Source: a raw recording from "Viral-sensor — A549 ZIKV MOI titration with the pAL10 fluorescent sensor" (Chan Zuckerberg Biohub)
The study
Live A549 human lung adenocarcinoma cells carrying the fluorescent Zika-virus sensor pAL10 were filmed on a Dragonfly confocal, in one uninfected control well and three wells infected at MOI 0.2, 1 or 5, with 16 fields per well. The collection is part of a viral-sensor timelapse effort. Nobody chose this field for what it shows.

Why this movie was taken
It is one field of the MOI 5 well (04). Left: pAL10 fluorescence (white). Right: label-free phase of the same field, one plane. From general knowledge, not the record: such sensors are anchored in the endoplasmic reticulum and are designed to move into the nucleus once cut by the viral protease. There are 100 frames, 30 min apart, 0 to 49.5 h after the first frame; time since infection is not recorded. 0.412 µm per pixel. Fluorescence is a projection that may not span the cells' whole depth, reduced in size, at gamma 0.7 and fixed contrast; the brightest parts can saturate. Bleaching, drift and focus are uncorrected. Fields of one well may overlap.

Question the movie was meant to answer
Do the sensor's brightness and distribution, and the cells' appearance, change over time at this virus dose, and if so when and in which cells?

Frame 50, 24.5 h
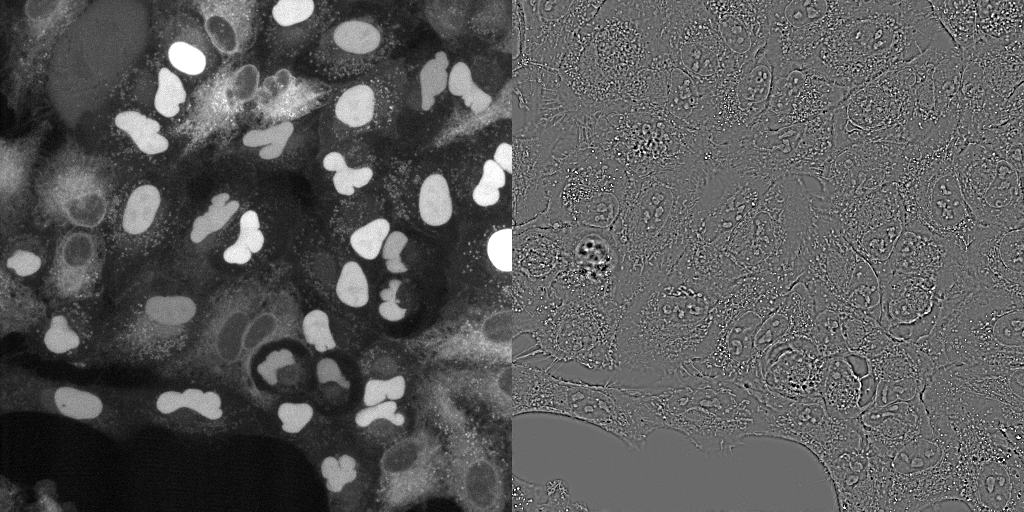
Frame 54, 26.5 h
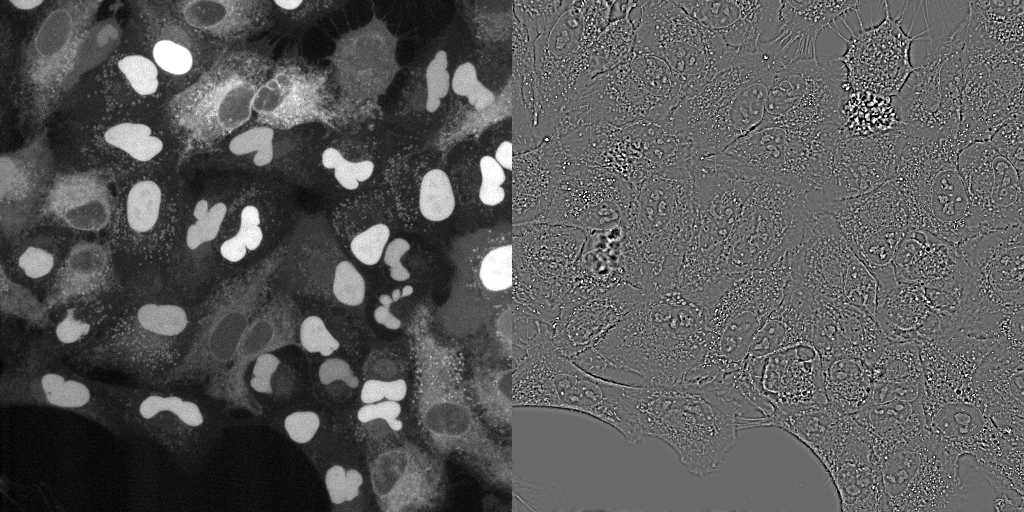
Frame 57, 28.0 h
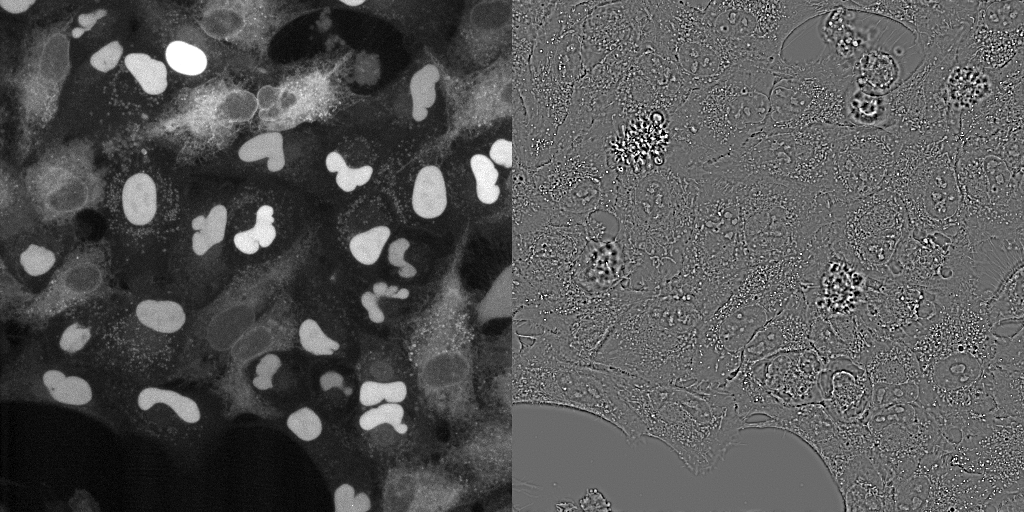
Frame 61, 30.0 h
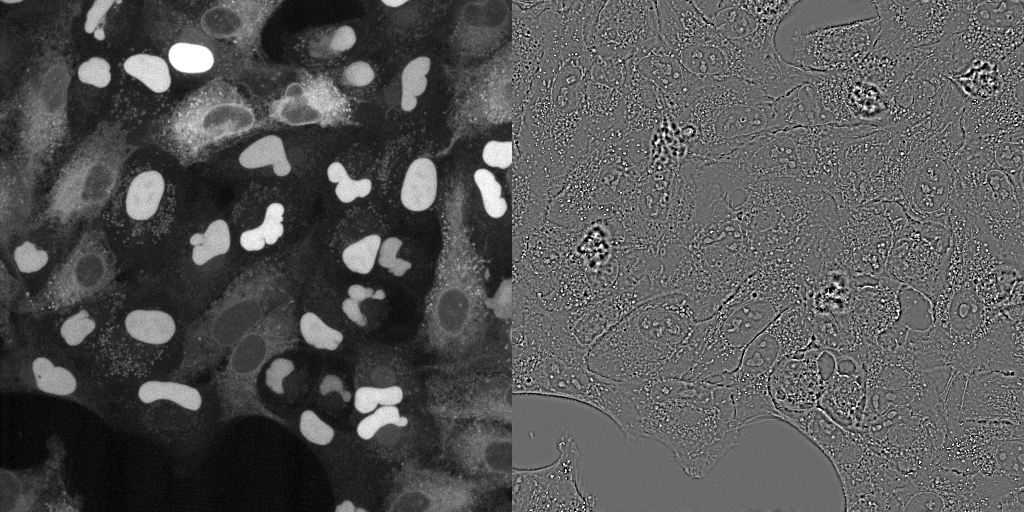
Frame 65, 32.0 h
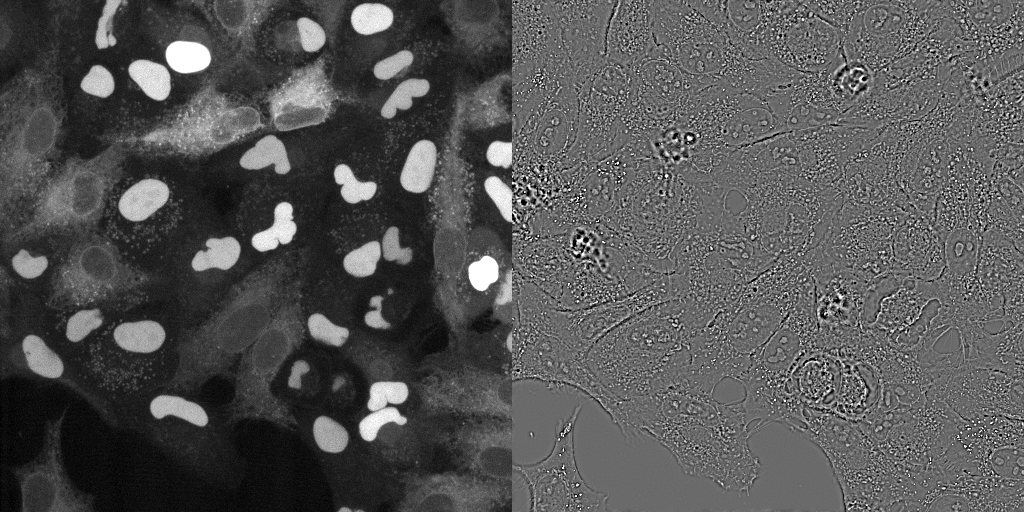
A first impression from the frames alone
Infected-looking cells contract, develop clear blisters and relax again, sometimes repeatedly. Seen: dark surrounds sharpen at 24.5 h, largely fade by 26.5 h and return by 30 h with clear spaces in phase around a granular body. Later the crescent-nucleus cell tightens to a granular sphere at 40-40.5 h, flattens by 41 h, tightens at 46.5 h, broadens by 47.5 h and dwindles again at 49.5 h. The top responder takes similar steps but is lost at 43.5 h. Established: Zika can cause massive vacuolation with paraptosis-like death in other human cells. Inference: this may be a reversible vacuolated or contractile state, with cycles of actomyosin contraction, osmotic blistering or recovery from sublethal caspase activity, rather than one-way death.

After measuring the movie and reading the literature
One Zika-infected cell blisters, relaxes, blisters again
In a Zika-infected culture, one cell whose infection sensor had moved into its nucleus lost its large clear compartments for two half-hour frames, regained them and stayed in place for about a day, so in this cell the change was not a simple one-way step to death.

Missing tests first: there is no membrane, fluid-phase or caspase marker, the interval is 30 min, and the control comparison is by eye because my automatic detectors failed on visible cases. Mechanism is therefore untested.

The sensor begins to enter nuclei at about 12-14 h of this MOI 5 film (supplied sheets). Roughly ten hours later, a few sensor-positive cells draw their granular cytoplasm into a compact body with smooth clear compartments and thin septa round it. In one, the crescent-nucleus cell, the compartments are large at 23.5-26 h, absent at 26.5-27 h and back at 27.5 h, then change frame by frame. In the same images at 26.5-27 h the adjacent left cell keeps its compartments, which argues against a focus change.

This cell also rounds and respreads. Its visible nuclear area falls below half its median in six episodes, for example 434, 137, 90, 392 px over frames 80-83; a neighbouring nucleus has none. I infer that the nucleus leaves the imaged depth as the cell rounds. The phase view is one plane and the projection may miss depth, so the size of each dip is not a cell size, but the phase pictures show rounding independently at frames 81-82.

Against a general claim: full loss and return was counted once, in 1 of 4 cells viewed closely, and cycling in 1 of 2 tracked. The left cell did not cycle. Area changes share r = 0.39 with the control nucleus, overall brightness falls, three of six episodes are single frames, the 46.5 h episode coincides with an adjacent cell's collapse, and the last has no recovery. The top responder was not tested.

Compartments occur in both other MOI 5 fields, from the same well: one cell kept them about 26 h, another lost them. None was noticed in two uninfected fields or one MOI 1 overview.

Whether they are compartments of the cell or retraction gaps crossed by fibres is unresolved; the sensor level inside them gave mixed answers.

Zika vacuolation with paraptosis-like features is known (PMC7508361), and A549 reporter cells mostly die after translocation (PMC5850402). What may be new is reversal and return in a single live cell; the key vacuolation paper could not be opened, so novelty is uncertain.

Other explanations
1) Retraction gaps: the cell rounds and respreads inside its neighbours' collar, retraction fibres appearing as septa (about 30%). For: rims run into neighbours' edges, struts look like fibres, sensor equals open gap in some boxes. Against: convex balloon at frame 66; particles and spurs inside.
2) Cell-in-cell, granular body inside another cell's vacuole (about 10%). For: outer granular collar in a check. Against: no clear second host nucleus.
3) Focus, projection, drift or an overlapping cell (about 5% for the main event). For: r = 0.39 shared area change, single-plane phase, projection that may miss depth. Against: adjacent cell keeps its compartments at frames 54-55; neighbour nucleus has no episode.
4) Slow apoptosis with blebbing (about 5%). Against: stays about 25 h and respreads.
Actomyosin, osmotic and sublethal-caspase causes are all untested.

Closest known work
Nearest opened: PMC7508361 (passages read): Zika-infected human myoblasts show strong vacuolation, ER changes, caspase-independent, paraptosis-like. Same virus and vacuolation; fixed electron microscopy, different cell, no relaxation in the passages returned. Left as new: one live A549 cell losing and regaining compartments.
PMC5850402 (passages read): Zika protease reporter in A549, filmed live; over half of cells die within 16 h of translocation, few survive. Same cell line and assay type; no vacuoles or reversal in the passages returned.
PMC5470047 (Monel 2017, massive vacuolization and paraptosis-like death): tried, not in the open collection, so whether it shows reversal is unknown.
Abstracts only, not opened: PMC11581322 (transient vacuolation on BK polyomavirus entry); PMC9944300 (giant vacuoles as inverse blebs); PMC5425256 (vaccinia ROCK-dependent contraction, calls contraction and blebbing common in viral infection); PMC10754076 (perinuclear flavivirus replication compartments).

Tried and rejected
Local-contrast map, void mask and closed-pocket detector missed or mislabelled visible compartments; their zeros do not count. Dark-ring score was contaminated by cell-free glass. Sensor level in compartments versus gaps was inconclusive. The stacked pair merged under the threshold and was dropped as a control. Cutoff sensitivity, top responder and close-up scoring of MOI 1 were not done.

